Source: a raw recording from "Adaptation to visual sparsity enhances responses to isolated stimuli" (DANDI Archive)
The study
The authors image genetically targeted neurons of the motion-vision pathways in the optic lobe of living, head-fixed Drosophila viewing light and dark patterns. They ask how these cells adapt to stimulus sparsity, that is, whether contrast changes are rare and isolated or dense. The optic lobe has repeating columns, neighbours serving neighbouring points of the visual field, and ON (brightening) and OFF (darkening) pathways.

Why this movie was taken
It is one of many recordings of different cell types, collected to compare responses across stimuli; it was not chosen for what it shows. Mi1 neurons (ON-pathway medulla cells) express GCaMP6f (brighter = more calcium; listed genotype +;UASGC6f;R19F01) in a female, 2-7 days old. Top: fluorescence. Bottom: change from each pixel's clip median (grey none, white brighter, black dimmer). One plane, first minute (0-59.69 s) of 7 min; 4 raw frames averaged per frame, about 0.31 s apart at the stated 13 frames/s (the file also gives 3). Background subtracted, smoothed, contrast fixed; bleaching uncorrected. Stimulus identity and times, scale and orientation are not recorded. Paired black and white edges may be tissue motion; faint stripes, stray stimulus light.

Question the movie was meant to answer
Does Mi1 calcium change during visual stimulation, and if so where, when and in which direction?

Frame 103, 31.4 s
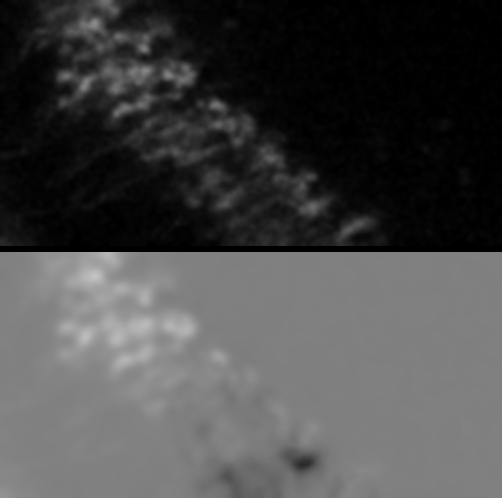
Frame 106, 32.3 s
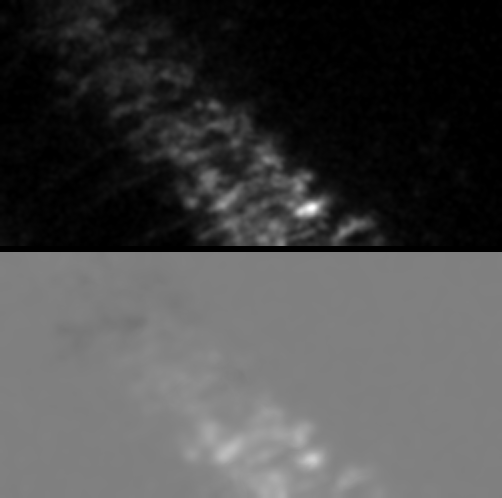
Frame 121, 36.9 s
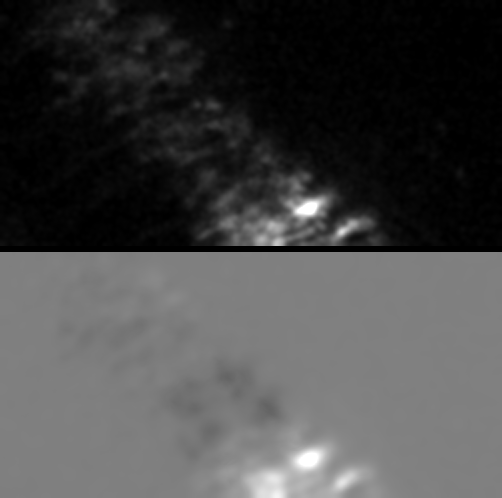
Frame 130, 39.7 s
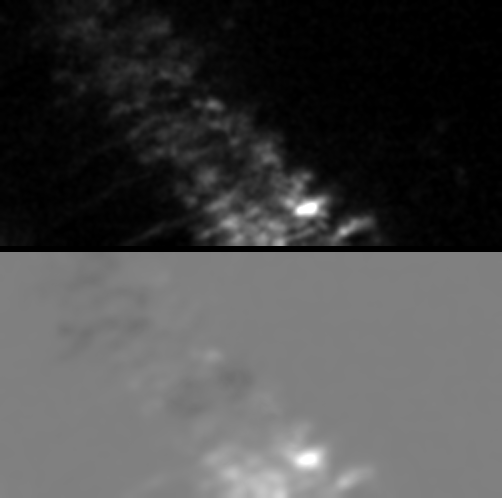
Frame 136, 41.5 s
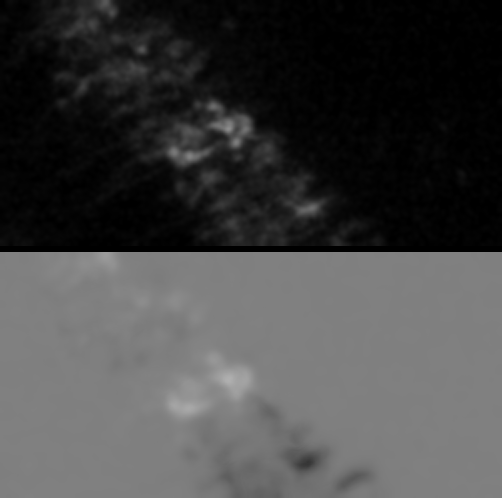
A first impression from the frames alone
A middle column group and the cut end repeatedly take opposite states, in both directions. Frames: the same middle group, with the same two lobes and sharp borders, is active with the cut end below median at 30.5, 41.5 and 52.6 s. With the cut end active, the middle group is below median at 28.9, 36.9, 49.2 and 55.7 s. In the sampled frames before about 20 s (11.7, 15.1, 18.5 s) the two could be active together. Established: Mi1 cells receive columnar L1 input, and wider-field feedback such as C2 can restrain them. Inference: either patches of opposite contrast fall on the two regions, or lateral inhibition couples them. The recurring pair with constant borders, appearing mainly later in the minute, would not be expected from freely varying patches of random shape and place. Large fixed stimulus tiles could still produce it.

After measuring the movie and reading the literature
Two column groups often brighten at different times
In one fly, two groups of motion-pathway cells tended to brighten at different moments in the gaps between stimulus-like events (the negative link held in 6 of 7 gaps) but brightened together during the events, and nothing measured shows that one group switches the other off.

The tests that would settle this could not be run: no stimulus log, no eye tracking, no C2 silencing, and only the first minute of seven. What follows is a pattern in one fly.

Mi1 cells are ON-pathway medulla neurons, about one per column. The first reader saw a middle group and the columns at the image edge take opposite states. All seven named moments are there, and they survive registration, although 55.7 s is marginal. The two-lobed middle patch sits at the same place at 30.5 and 41.5 s.

As a rule it is limited. Eleven whole-layer events drive both groups, so over the clip they correlate at +0.55. Only in the gaps do they oppose: r=-0.34 after 21 s, negative in 6 of 7 gaps, shuffle p about 0.01; leaving out the frames that defined the regions gives -0.25. The groups differ in 38 of 60 gap frames and agree in 22. The pair was chosen by eye, other tile pairs reach as low, and mean correlation is positive at every distance. The opposition is not confined to later times (r=-0.26 before 21 s). The middle group never falls to its lowest level while the cut end is bright, so suppression is not shown. A lagged order, cut end then middle by about 1.5 s, is also suggested (r=+0.71) but reverses once.

Three Mi1 flies share event times, with intervals correlating at 0.92-0.98 and onset direction alternating in 8 of 9, 9 of 9 and 7 of 9 events. I infer moving bars or edges. Activity between events is hardly shared. By one threshold I counted 11 local gap patches in this fly, 1 in rec_16123674 and 16 in rec_16123867. The first comparison argues against a strong shared pattern in the gaps; the second shows this fly is not unique, and its mean trace resembles this one at +0.40. Patches are absent in one of two low periods.

I favour local patches, endogenous or caused by eye movement, that are mostly independent (about 45%). Unrecorded patterns are close behind (about 35%), reciprocal inhibition about 10%, hand-over and artefact about 5% each.

The nearest paper opened, PMC13211874, shows C2 restraining Mi1; PMC10103069 shows retinal movements activating other visual neurons. Neither shows alternating Mi1 groups. The source paper could not be opened; its abstract does not mention them.

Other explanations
1. Unrecorded patterned stimulus in the gaps, possibly different for each fly or seen at different places (about 35%). For: study topic is sparse and dense patterns; cut-end mean rises to 1.3 in the 1.3 s before events; patches in rec_16123867. Against: rec_16123674 almost silent in gaps. Needed test, cannot be run: regress out each column's luminance; no stimulus log.
2. Reciprocal inhibition between the groups, e.g. C2 feedback (about 10%). For: r=-0.34, 6 of 7 gaps, weak opposite changes. Against: positive mean correlation at every distance, middle not below its lowest level, pair chosen post hoc. Needed test, cannot be run: one-location flash, C2 silencing.
3. Ordered hand-over, cut end first, middle about 1.5 s later (about 5%). r=+0.71 at 1.5 s, +0.46 at 1.2 s, gap shuffle p<0.001 and 0.024. Seen at 29.2 to 30.5 and 40.0 to 41.8 s; reversed at 52.9 to 55.1 s; only about 25-30 frames remain at these lags and the lag was not chosen in advance.
4. Retinal movements across edges: included in the best explanation; for: PMC10103069; eye position unmeasured.
5. Motion, display, saturation, averaging (about 5%). Registration leaves r at -0.35; at most 0.2% of pixels saturate.

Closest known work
Nearest, opened in passages: PMC13211874. C2 silencing raises Mi1 peak ON responses and delays its temporal filter, leaving its spatial receptive field unaltered; the authors suggest C2 may build centre-surround. Same: Mi1, GCaMP6f, inhibitory feedback. Differs: stimulus-driven averages, no column groups alternating. PMC10103069, opened in passages: spontaneous retinal movements shift receptive fields and small saccades activate visual neurons. Differs: LC14 and HS/VS electrophysiology, no Mi1. PMC11450186, opened in passages: luminance gain with spatial pooling; nothing comparable in those passages. PMC6079023, abstract only, not opened: inhibiting L1-Mi1 pathway lowers Mi1 calcium. Left as possibly new: only local Mi1 gap patches not shared between flies, unproven.

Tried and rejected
Whole-clip correlation (+0.55). Negative correlation as a function of distance (mean positive). Repeating stimulus within the clip (no clean period). Fixed delay to next event (scattered). Opposite-state fraction (p=0.09); circular-shift test on r gave 0 of 54 shifts, but shifts are not independent. Patch fit at 52.6 s failed. My earlier reading that both comparison flies were quieter: withdrawn after counting (1 and 16 patches). My earlier reading that patches vanish in darkness: held in 1 of 2 windows. Literature searches on adult spontaneous activity found nothing relevant.
Could processing cause it? Averaging 4 raw frames (0.31 s) blurs time but patches last several frames; background subtraction takes one value per frame from the dark field and cannot make opposite signs locally; the clip-median panel does exaggerate 'below' because the median includes the raised 8-20 s, so fluorescence was used. Only the first of 7 minutes could be tested; out-of-plane columns cannot be seen.

